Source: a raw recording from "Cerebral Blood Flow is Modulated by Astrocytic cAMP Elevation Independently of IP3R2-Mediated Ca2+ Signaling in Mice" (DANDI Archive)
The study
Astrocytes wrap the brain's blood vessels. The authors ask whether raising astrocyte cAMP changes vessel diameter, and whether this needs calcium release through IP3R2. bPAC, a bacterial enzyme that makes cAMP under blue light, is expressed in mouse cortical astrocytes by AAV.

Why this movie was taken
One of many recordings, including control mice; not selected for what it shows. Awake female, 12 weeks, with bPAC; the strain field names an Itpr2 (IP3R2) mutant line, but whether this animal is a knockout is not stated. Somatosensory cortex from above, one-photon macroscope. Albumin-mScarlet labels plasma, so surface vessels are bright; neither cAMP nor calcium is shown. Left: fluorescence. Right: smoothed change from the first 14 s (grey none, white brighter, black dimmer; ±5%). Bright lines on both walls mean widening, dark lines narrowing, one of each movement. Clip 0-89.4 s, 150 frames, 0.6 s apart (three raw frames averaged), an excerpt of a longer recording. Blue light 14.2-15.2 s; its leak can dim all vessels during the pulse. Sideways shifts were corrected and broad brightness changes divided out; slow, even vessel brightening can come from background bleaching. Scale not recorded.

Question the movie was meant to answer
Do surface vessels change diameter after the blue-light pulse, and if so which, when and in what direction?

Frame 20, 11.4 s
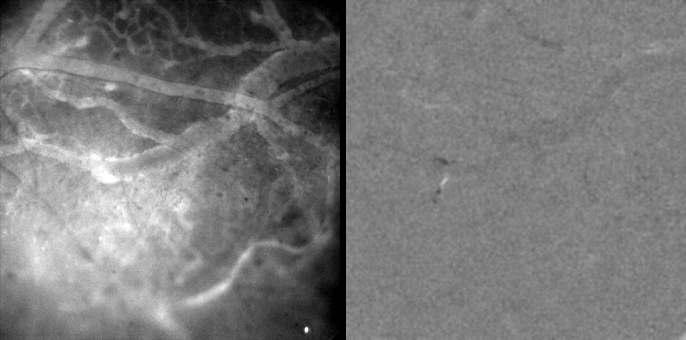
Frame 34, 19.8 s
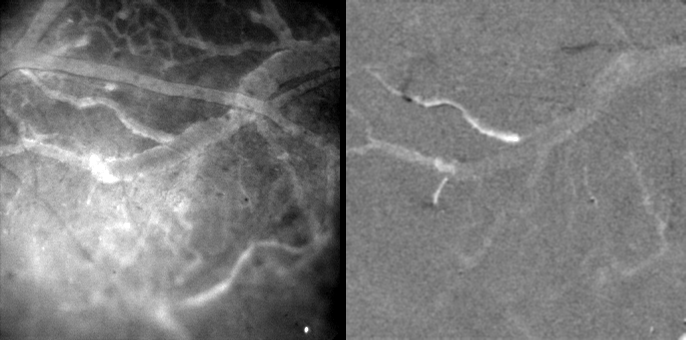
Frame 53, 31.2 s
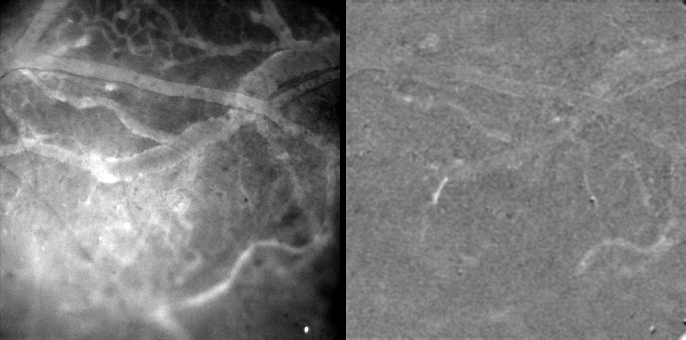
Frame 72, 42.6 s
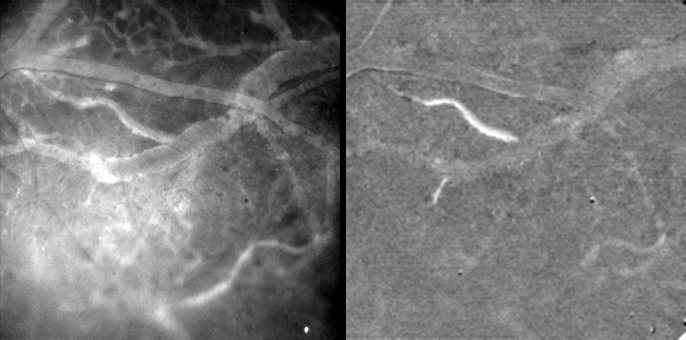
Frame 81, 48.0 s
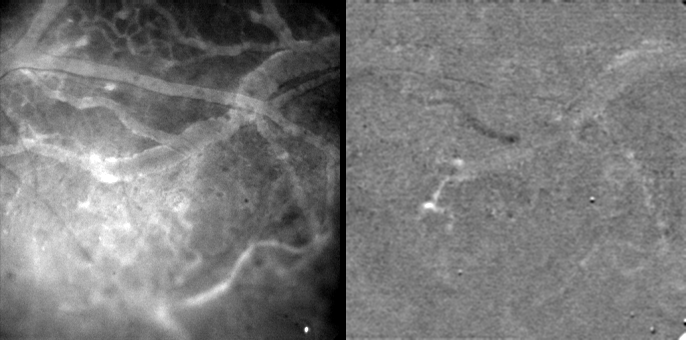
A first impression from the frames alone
A connecting venule repeatedly reverses flow, discharging and then drawing plasma-rich blood back from its trunk. Seen: a cycle recurs before and after light (7.2, 20.4, 27.6, 45.6, 49.2, 76.2, 83.4, 88.2 s). The far half darkens and the trunk end brightens, often with a thin stream leaving along the trunk's near wall. A bright front then runs away from the trunk (51.0-51.6, 70.8-72.6, 83.4-85.8 s) and fills or crosses the branch in 1-2 s. Known: cells and plasma separate at branch points, and a layer near vessel walls is poor in red cells. Inference: the venule links veins at nearly equal pressure. On reversal it may skim the plasma-rich wall layer of the trunk, which would explain why the incoming column is brighter than average blood. The background does not mention venous reversal.

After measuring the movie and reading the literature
Plasma-rich plugs repeatedly run up a brain venule
In one branch of a surface brain vessel in an awake mouse, 15 times in 90 seconds plasma-rich blood gathered at its mouth and brightness then passed up the branch away from the larger vessel, but blood was seen to move first one way and then the other in only one of those cycles.

Reversal is the boldest part of this finding and the least shown. Blood was tracked moving toward the broad vessel and then away from it in 1 of 15 cycles (frames 83-87, 49-52 s). Red-cell tracking, trunk direction and the raw 5 Hz frames were not available.

What is well shown is a repeating sequence in one winding branch of an awake mouse. The plasma label is bright where red cells are few. Fifteen times the end next to the broad vessel brightens, and a median of 1.2 s later the far part does; 14 of these pairings are clean. Kymographs show the bright columns running up the branch, away from the broad vessel. Of 68 frame-to-frame matches, 51 point away, 14 are still and 3 point toward; random pairs split evenly. A thin bright stream lies along the near wall to the right of the junction before the run and fades during it, clearly in 10 of 15 cycles. The far half darkens in many cycles but not all. In the strongest, bright margins stay around a dark core, so the vessel has not collapsed.

A branch that always flows away but pauses would explain most cycles, with the stream passing its stalled mouth. I put reversal in most cycles at 0.4.

The source of the plasma-rich blood is also open. In 14 of 15 cycles the near end has dropped below half its peak when the far part peaks, although it remains above rest. That suggests a limited plug, not continued skimming from the trunk. Skimming at low flow could make a plug; so could feeders at fixed places, where bright and dark first appear. The wall left of the junction dims during the stall, which my preferred direction of trunk flow does not explain.

The cycle goes with small widenings of a nearby artery (p=0.013). Cause is untested: the artery's centre also shifts with the cycle (r 0.38), and body movement was not recorded.

Averaging three frames could blur or alias faster oscillations, but would hardly give one-sided, ordered delays in 14 events. Image shifts do not follow the cycle; a sharpness index does, but over a region containing the branch. The excerpt has 14.2 s before light, so no light effect can be judged.

None of five other movies shows such fronts, and none shows this vessel. The source paper was not found. The nearest work opened is unequal splitting of cells and plasma in artificial networks (PMC7571285). What remains new is one vessel in one animal; red-cell line scans on both sides of such a junction would decide it.

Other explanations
1. One-way flow away from the trunk with pauses, no reversal in most cycles. For: 51 of 68 shifts away; only 1 of 15 events with a tracked movement toward the trunk; the wall stream could be the bright wall layer seen left of the junction passing a stalled mouth. Against: frames 83-87. As the account of most cycles: about 0.4.
2. Fixed feeders (junction bulb; x about 125; side twig at about 185) deliver plasma-rich or cell-rich blood. For: bright and dark start at these places in repeated events, and the left tributary's bulge brightens at the same time (r 0.7). It rivals the source, not the motion. About 0.45 for the source.
3. Trunk flowing right to left, with the stream skimmed into the branch. For: in the stalled phase the near wall left of the junction dims by about 30 raw units while the right brightens by about 46 (r -0.62 with the near end); my preferred direction does not explain that dimming. Against: the stream is gone when the branch fills fastest; the trunk widens to the right and the branch meets it at an acute right-facing angle. About 0.2.
4. Compression and refilling. For: coincidence with artery widening. Against: margins stay in place around a dark core and the near end is bright while the far half is dark. About 0.05.
5. Focus, movement or averaging. Against: ordered delays and one-sided shifts, no shift correlation. For: sharpness index r 0.66, not independent of the branch. Oscillation faster than about 1.2 s would be blurred or aliased by three-frame averaging; a consistent sign over 14 events argues against it. About 0.05.

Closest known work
Nearest opened: PMC7571285 (passages): in artificial networks red cells divide unequally at diverging branches, low-flow branches usually receiving disproportionately few. Same: a principle that could make a plasma-rich branch. Differs: in vitro. Left as new here: one in vivo surface branch with repeated plugs of plasma-rich blood.
PMC12361817 (passages): in awake mice vasomotion at 0.05-0.25 Hz passes from arterial walls to veins in about 0.3 s. Same: artery-linked venous change at a similar rhythm (median interval here 4.2 s). Differs: flow index, no venous reversal in the passages read.
PMC11931294 (passages): locomotion gives an early haemoglobin fall in a large draining vein. Differs: no direction measured in the passages read.
PMC4332216 (passages): neonatal pial venous plexus; context only.
PMC12698288 (passages): plasma labels; method only.
PMC8298457 (abstract only): pulsatile flow in eye vortex veins joined by anastomoses; disease.
From memory, unchecked because the searches ran out: reversal in upstream vessels after venule occlusion, and connecting vessels that switch direction.

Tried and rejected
Collapse or refocusing (profiles and lags). Continued skimming as the source (near end drops in 14 of 15). Direction at rest (uniform branch, not measurable). Trunk direction from lags: trunk sites all brighten 1.2 s after the left tributary, with no order among them. Fronts in other movies. Light dependence (one trial). Speeds above 70 px per 0.6 s (raw frames not available). Three last searches were refused because the search allowance was used up.

